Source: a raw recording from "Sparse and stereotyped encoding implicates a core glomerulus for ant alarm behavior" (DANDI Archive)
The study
The authors use two-photon calcium imaging in living clonal raider ants (Ooceraea biroi) to ask how alarm pheromones are represented across the glomeruli of the antennal lobe, the brain's first smell centre, and how alike this is between individuals.

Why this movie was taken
It is one of many recordings, in several ants, of alarm pheromones, general odorants or a paraffin oil control; this ant belongs to the unilateral alarm pheromone set. The worker (clonal line B, 92-99 days into adulthood) carries ObirOrco-QF2, 15xQUAS-GCaMP6s and ie1-DsRed. GCaMP6s in olfactory sensory neuron axons brightens as calcium rises. 6-methyl-5-hepten-2-one (48%) is given from 2.3 to 7.3 s. Right antennal lobe; up lateral, right anterior, though the picture may be rotated or mirrored. Left: fluorescence, dim planes brightened. Right: largest dF/F among planes against the first two volumes, black 0% or less to white +174%; falls are not shown. 40 volumes, about 1.2 s apart, 0 to 47.18 s; 0.385 µm per pixel. Maximum projection of 8 planes, 15 µm apart, 35-140 µm deep, so depth is lost. Sideways movement was cancelled; depth drift and bleaching were not, and movement can cause speckle, patches or bright edges at right.

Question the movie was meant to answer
Does calcium in the antennal lobe change around the odour stimulus, and if so where, when and for how long?

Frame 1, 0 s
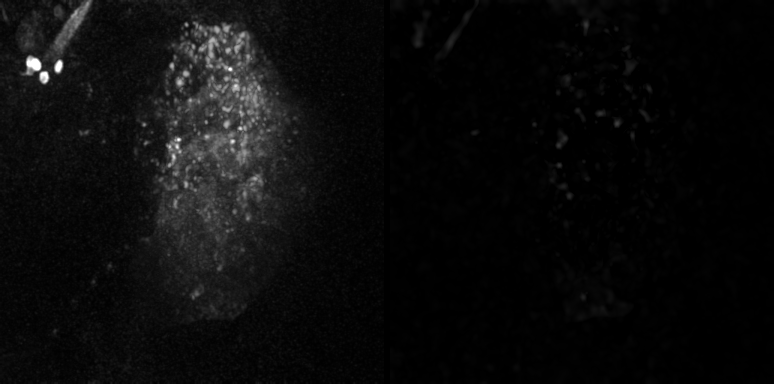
The antennal lobe is at rest here, about two seconds before the odour arrives. Olfactory sensory neurons in the antenna send their axons into this lobe, where they end in glomeruli, small knots of synapses onto local interneurons and projection neurons. In insects generally, neurons sharing an odorant receptor converge on the same glomerulus, so an odour becomes a spatial pattern of active glomeruli. Orco is the co-receptor these odorant receptors need, and its promoter puts GCaMP6s in these axons, so the signal reports sensory input rather than the lobe's output.

Resting GCaMP6s outlines an elongated lobe, with many bright grains laterally and a smoother glow medially; the grains are probably axon terminals or bundles, and resting brightness mixes sensor amount with calcium. The few very bright bodies outside the lobe are probably cells, of uncertain identity.

The dF/F map is nearly black. Its faint scattered spots are probably noise, slight movement or spontaneous activity, especially as this volume is itself part of the baseline. The ketone, an alarm pheromone in several ants, will now test whether the axons respond in a few glomeruli or many, and for how long.

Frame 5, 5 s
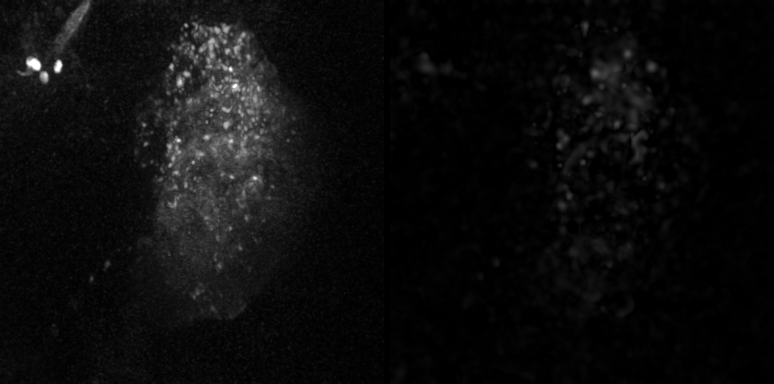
No strong odour response is clear yet, although the ketone has been on for nearly three seconds. The first candidate for sensory input is a small spot at the anterolateral edge of the lobe, only about 4 µm across. It is absent at 4 s and appears by 5 s in one volume, and the terminals there brighten in place in the resting picture. If real, a few axons are firing, so calcium enters their terminals through voltage-gated channels.

A smoother glow also covers the lateral lobe and strengthens a little from 2 to 5 s, but it is weaker evidence. A faint glow sits in part of this area at 1 s, before the odour. The step at 2 s is partly expected, because it is the first volume not used as its own reference. Meanwhile, individual grains in the resting picture brighten or fade, and thin curved edges and speckle appear across the lobe and around the bright bodies outside it, which suggests that the brain is shifting in depth. Persistence through odour offset, or decay after it, should help separate axonal calcium from movement.

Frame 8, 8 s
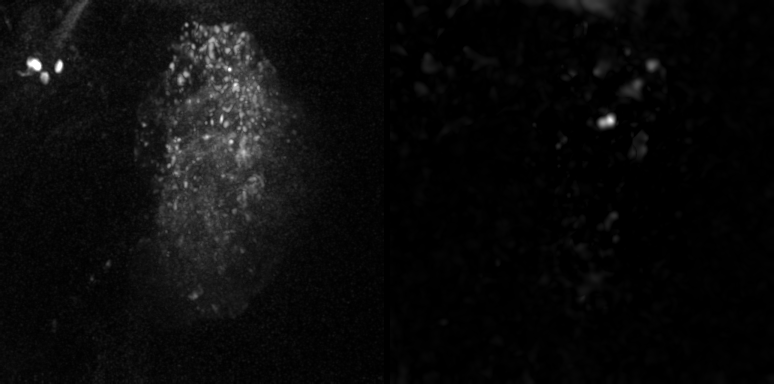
A few small groups of sensory terminals in the lateral half of the lobe now carry the strongest signals. The anterolateral spot that appeared at 5 s holds its level from 6 to 8 s, through odour offset, while speckle around it fades. That steadiness favours calcium in a few axons, although a local shift could still mimic it.

A compact pair of spots is far brighter. It emerges from a faint row at 6 s, stands out at 7 s and nears the top of the dF/F scale at 8 s, just after offset. The timing suits an odour response, and odour delivery, accumulating calcium and slow GCaMP6s kinetics could all slow its rise. However, the pair is grain-sized, about 4 to 5 µm across, rather than glomerulus-sized, and very bright grains appear in the resting picture at the same place, so a grain moving into an imaged plane is just as likely.

Between these and the medial lobe, toward the anterior edge, a faint oval outline about the size of a glomerulus is just visible. The earlier diffuse lateral glow has largely gone, so much of it was probably movement. Dark areas cannot reveal inhibition, because falls are hidden. The glow beyond the lobe's lateral edge is probably movement.

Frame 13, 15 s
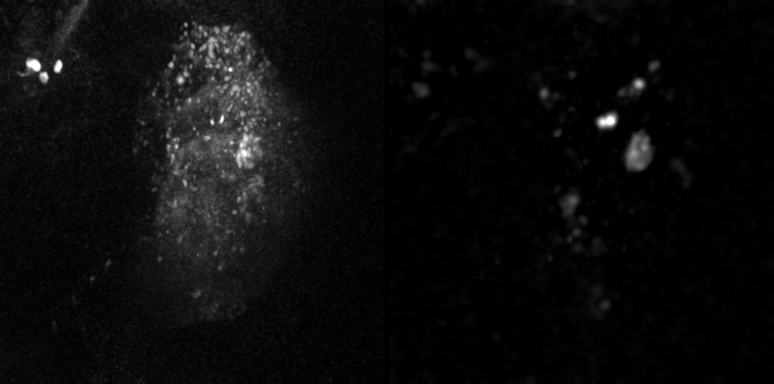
A glomerulus-sized patch of axon terminals is now the strongest candidate for an odour response. Beside the compact pair, toward the presumed anterior edge of the lobe, an oval region that was faint at 8 s strengthens, with some fluctuation, to about 20% mean dF/F at 12 s and 30% by 15 s. The matching terminals brighten in the resting picture. Such a bounded rise fits one receptor class, or a few, driving calcium into a shared glomerulus. In a second trial of this ketone in the same ant, a patch with the same position and outline rises from about 10 s while the rest of the lobe is quiet, which makes calcium more likely than drift.

The rise outlasts the odour by almost eight seconds, longer than GCaMP6s decay alone should explain. Late peaks are usual here: earlier work with this ant and set-up averaged peak responses over volumes 9 to 14 (PMC11265976), about 10 to 16 s at this volume rate. Odour clearing slowly or prolonged firing could contribute.

The anterolateral spot holds until 12 s, then starts to fall. The pair remains bright but flickers and coincides with very bright grains, so it remains doubtful. Other small spots persist laterally, and new patches appear farther medially at 13-15 s; their late onset suggests drift or spontaneous activity.

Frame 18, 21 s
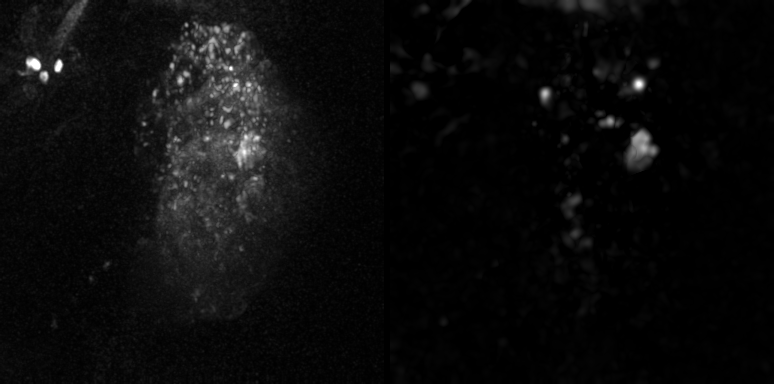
A glomerulus-sized group of axon terminals holds its raised calcium signal, still without clear decay about 13 s after odour offset. The oval anterior patch stays bright from 15 to 21 s, as does its terminal cluster in the resting picture, while its outline alternates between a smooth oval and a lobed form with a side bump.

That alternation exposes movement. The compact pair is strong at 15 and 19 s but weak at 16-18 and 21 s, while two small spots lateral and posterolateral to the patch tend to do the reverse. The brain is probably switching between two depths, so the pair's flicker is best read as grains entering and leaving planes. The patch survives both positions, which favours real calcium, and bleaching would only dim it. Odour clearing slowly or prolonged firing could sustain it.

The anterolateral spot does recover. It falls smoothly through 18 s and is close to its starting level at 19-21 s, without following the two-position flicker. It therefore behaves like a brief odour response in a few axons: up within about 2.5 s of onset, held past offset, then down within roughly 10 s. The medial patches weaken and fluctuate, and the glow beyond the lateral edge is probably movement.

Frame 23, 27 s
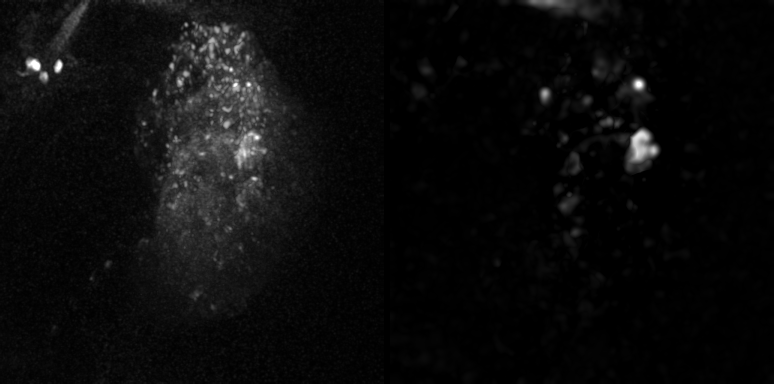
The axon terminals in the anterior patch still show no recovery, almost 20 s after odour offset. In volumes where the lobe sits near its earlier depth, the patch has levelled off at about 40 to 45% mean dF/F from 19 to 25 s, so these terminals have reached a plateau rather than continuing to load with calcium. The compact pair flares at 22 s, when the patch is again a smooth oval, and is weak again by 27 s, which fits a change in depth.

The patch keeps its lobed form from 23 s on, and its lateral part brightens further by 27 s. That late rise has no stimulus behind it and comes as the resting terminals elsewhere begin to change their pattern, so it probably adds a depth effect to the response. Odour clearing slowly or prolonged firing could still hold the plateau itself.

A thin curved band becomes clearer from 24 to 27 s, running from the patch posteriorly toward the medial row of faint patches. It is probably a glomerular border or axon bundle drifting into view, since its onset is so late. No broad wave of sensory activity spreads across the lobe.

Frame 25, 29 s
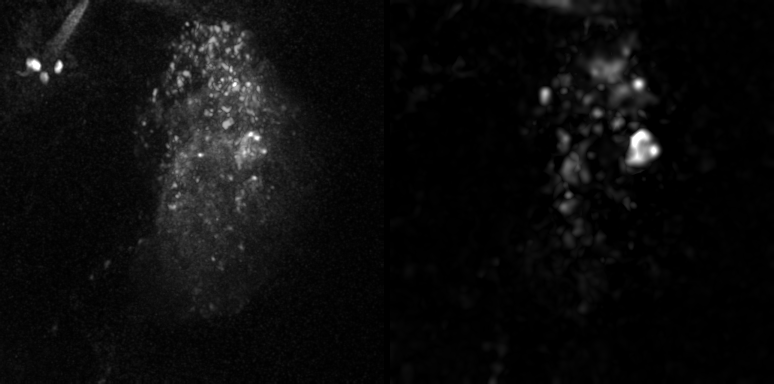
The lobe probably shifts in depth again, rather than many receptor classes firing together. From 27 to 29 s, weak patches and grain-sized spots multiply across its lateral half and along the medial row, and two diffuse areas near the lateral end strengthen. At the same time the resting terminals change their pattern, with some grains appearing and others fading. A late burst of sensory activity more than 20 s after odour offset is possible, but it should brighten terminals in place rather than replace some with others.

The anterior patch stays strongly raised but changes from an elongated, lobed form to a compact triangle. Its medial tail disappears and its bright parts follow a few discrete grains, so at least some of its signal now comes from different terminals being sampled. The extra brightness at this moment is therefore not good evidence for more calcium. The response that built up before the shift probably persists beneath it, but its size cannot be read at this depth. The curved band is largely gone by 29 s, which suits a structure passing through the imaged planes.

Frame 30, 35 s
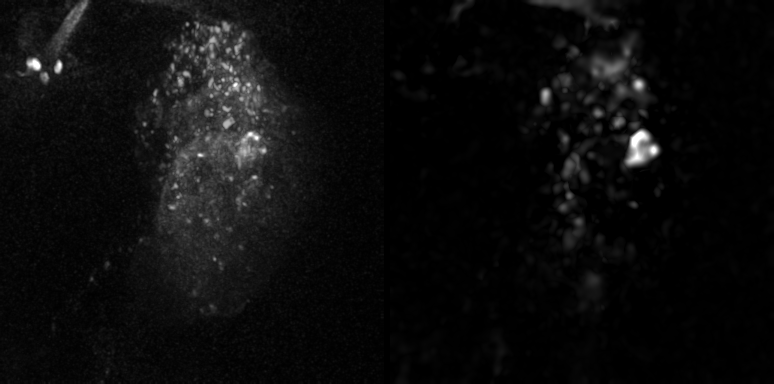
The anterior group of axon terminals settles into a steady state, with neither recovery nor further growth 28 s after odour offset. From 29 to 35 s it keeps the same triangular outline, with a bright knob on its anterior side and a dimmer centre, and its terminals stay bright in the resting picture. Its mean dF/F, about 60 to 70%, probably combines two things: calcium still high from the response that began before the shift, and a fixed offset from comparing terminals at this depth with baseline values from the old one. The offset would last as long as the lobe stays here, so the steadiness alone does not show continued firing.

The weaker spots across the lateral half and medial row mostly hold their places too, but many dim together at 34 s and partly return at 35 s. Such shared flicker suggests small depth movements rather than separate receptor classes firing in step. The curved band faintly reappears at 31, 33 and 35 s, so it moves in and out of view rather than passing through once, as I suggested. No new sensory response appears.

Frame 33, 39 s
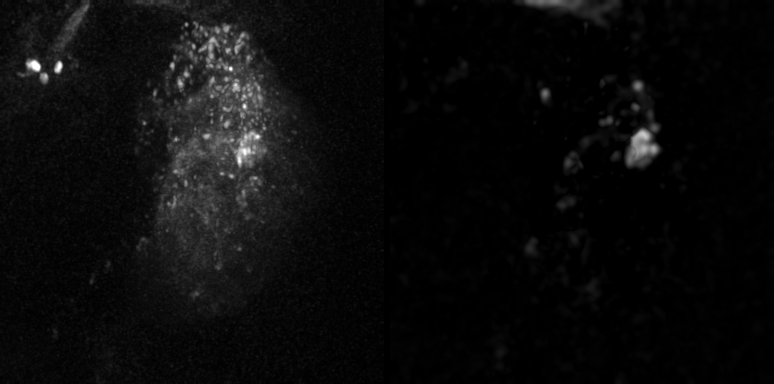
The lobe probably moves back toward its baseline depth within one volume. The patches, triangle and grain-sized spots hold from 35 to 38 s, then most of the lateral and medial spots vanish together, while the resting terminals change their pattern and a conspicuous block-shaped grain disappears. Receptor classes that stopped firing would lose their signal more gradually through GCaMP6s, and would not rearrange their terminals, so the late widespread activity was mostly movement.

The anterior patch survives this shift. Its triangle, bright knob and dim centre give way to a fuller, grainier, dimmer oval, so those features belonged to the other depth and exaggerated the rise. What remains, about 45% mean dF/F, is close to the level it held from 19 to 25 s, before the large shift. That supports lasting axonal calcium in one glomerulus about 31 s after odour offset, with little decay. The match to baseline is imperfect: a few small spots and the glow beyond the lateral edge remain, and falls are hidden. Odour clearing slowly is only a guess at the cause.

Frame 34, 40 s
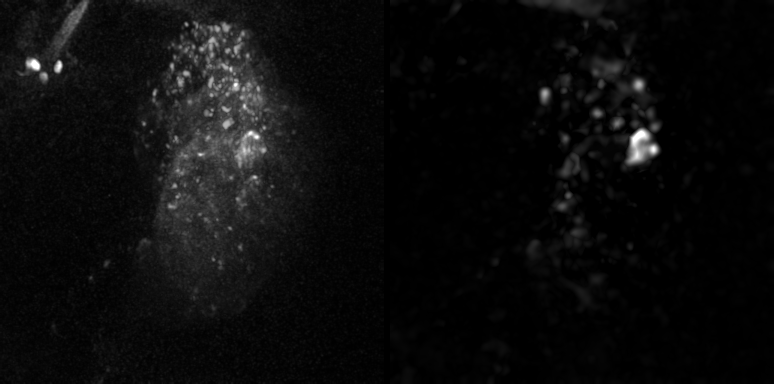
The lobe probably returns to the depth it held from 29 to 38 s. Between 39 and 40 s the spots across the lateral half and along the medial row reappear together. The anterior patch regains its triangle, bright knob and dim centre, and the block-shaped grain is back among the resting terminals. Sensory neurons could fire again this fast, since GCaMP6s rises within about a second, but renewed firing would not also restore one particular arrangement of terminals.

The patch's jump in brightness therefore says little about calcium: its terminals are raised at both depths, but how much depends on which are sampled. The lower level at 39 s is the safer measure of what remains of the response, and this volume neither strengthens nor weakens it. The curved band is faintly visible in both volumes, so it is not tied to one depth. No new odour response appears.

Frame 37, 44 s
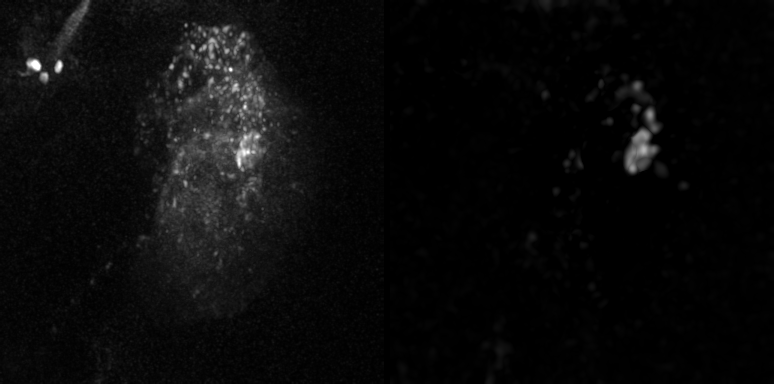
The lobe probably moves toward its baseline depth again, leaving one group of sensory terminals still raised about 36 s after odour offset. From 40 to 42 s the displaced pattern holds, and the triangle only extends slightly. By 44 s nearly all the lateral and medial spots fade, the block-shaped grain disappears and the patch becomes a dimmer, lobed oval, much as at 39 s. The lobe therefore revisits similar positions, although the resting terminals do not fully regain their first arrangement. The glow beyond the lateral edge was strong at 39 s when the spots were few and has faded steadily since, so it does not follow them and probably reflects a separate movement at the tissue edge.

The patch and its terminal cluster now stand out where the map is otherwise nearly dark. Its mean dF/F, a little above 40%, is about the level seen at 39 s, which favours lasting axonal calcium in one glomerulus. Hidden falls make the match to baseline look better than it is. A short chain of spots lateral to the patch has strengthened since 39 s at both depths, so adjacent terminals may be active late or the tissue may be drifting slowly there.

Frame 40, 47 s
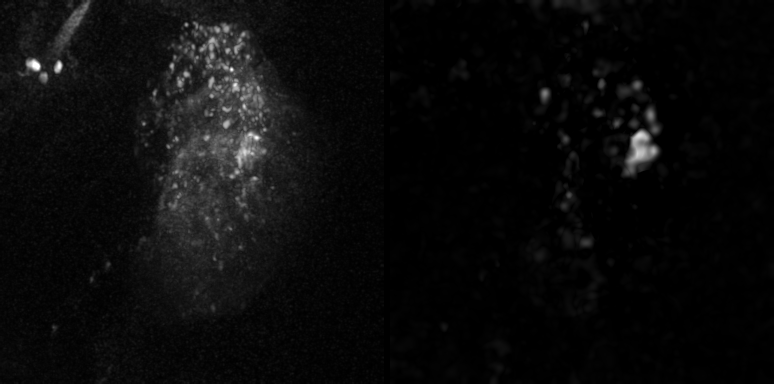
The anterior group of sensory terminals is still raised at the end of the recording, about 40 s after odour offset, while the lobe probably drifts back toward its displaced depth. From 44 to 46 s the patch changes gradually from a lobed oval to a tapered form, with its mean dF/F steady just above 40%. By 47 s it is a brighter triangle with its anterior knob, and spots have multiplied laterally and along the medial row. These intermediate forms show that two fixed positions is too simple. The glow beyond the lateral edge returns by 46 s while spots are few, then mostly fades as they multiply, so it again behaves as a separate movement.

Overall, sensory input to this ketone looks sparse. One glomerulus-sized patch is faint at 8 s, clear by 12 to 15 s and never recovers; a second trial in this ant shows the same patch, so an odour response is more likely than drift, though drift inflates its size. A small anterolateral spot gives the only brief, odour-timed rise, from 5 s to about 20 s, but that second trial does not clearly show it. Odour clearing slowly or prolonged firing could sustain the patch; paraffin oil trials would help separate these from handling and drift.

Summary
Olfactory sensory neurons carry odour signals from the antenna to glomeruli in the antennal lobe. When they fire, calcium enters their terminals and GCaMP6s brightens. At 0 s the lobe was near rest. During the ketone, from 2.3 to 7.3 s, no broad wave of input followed. A small anterolateral spot appeared at 5 s, held until about 12 s and was near its starting level by about 20 s. A compact pair of lateral spots emerged at 6 s and was strong at 8 s, but later flickered as other terminals changed, so it is probably grains entering and leaving the imaged planes. Anterior to it, a glomerulus-sized group of terminals was faint at 8 s, clear by 12 to 15 s and still raised at 47 s. At 29 s many small spots appeared across the lateral half and medial row. Most vanished within one volume at 39 s, returned at 40 s and faded again by 44 s, which points to the brain shifting in depth. The anterior group stayed raised throughout, although its shape and brightness changed with depth.

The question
Calcium probably does change around the odour, sparsely. The best candidate is the anterior patch, about 10 µm across: absent at 0 s, faint at 8 s, about 20% mean dF/F at 12 s, and 40 to 45% from 19 to 25 s and again at 39 and 44 to 46 s, when the lobe was nearer its first depth. It lasts at least 38 s and its end is not seen. In a second trial of the same ketone in this ant, the same patch rises from about 10 s with the rest of the lobe quiet and stays raised to 47 s. In another ant, given 12% ketone with a steadier lobe, a single similar patch also rises late and lasts. Together these favour an odour response over drift, which inflates its size here, especially from 27 to 38 s. Sparse responses to other alarm pheromones are known in this ant (PMC11265976). The anterolateral spot is the only brief, odour-timed rise, but it is small and not clearly repeated in the second trial, so it is tentative. The widespread spots at 29 s are mostly movement. Falls are hidden, and no paraffin oil trial was compared.

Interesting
1. One glomerulus-sized group of terminals stays raised about 40 s after odour offset. This could mean prolonged firing in one receptor class, odour clearing slowly, or a response with some drift added. Confidence that the signal rises and persists is high; that it is largely axonal calcium, moderate to fairly high; in what sustains it, low. Ketone and paraffin oil trials at several doses, with depth registered to a calcium-independent label and odour measured at the antenna, would test it.

2. The lobe seems to move between depths, sometimes within one volume (38 to 40 s). Muscle contraction, gut movement or haemolymph pumping could drive this, and alarm odour might increase it. Confidence in movement is high; in any link to odour, very low. Filming the body while tracking brain depth, with and without odour, would test it.

3. Two groups of terminals may follow different time courses: the anterolateral spot rises within about 2.5 s of odour onset and recovers, while the anterior patch rises late and does not. If both are calcium, their receptors may differ in sensitivity or in how fast they stop firing. Confidence is low, because the spot could be a local shift. Repeated trials imaging these two places at single depths and higher speed would test it.

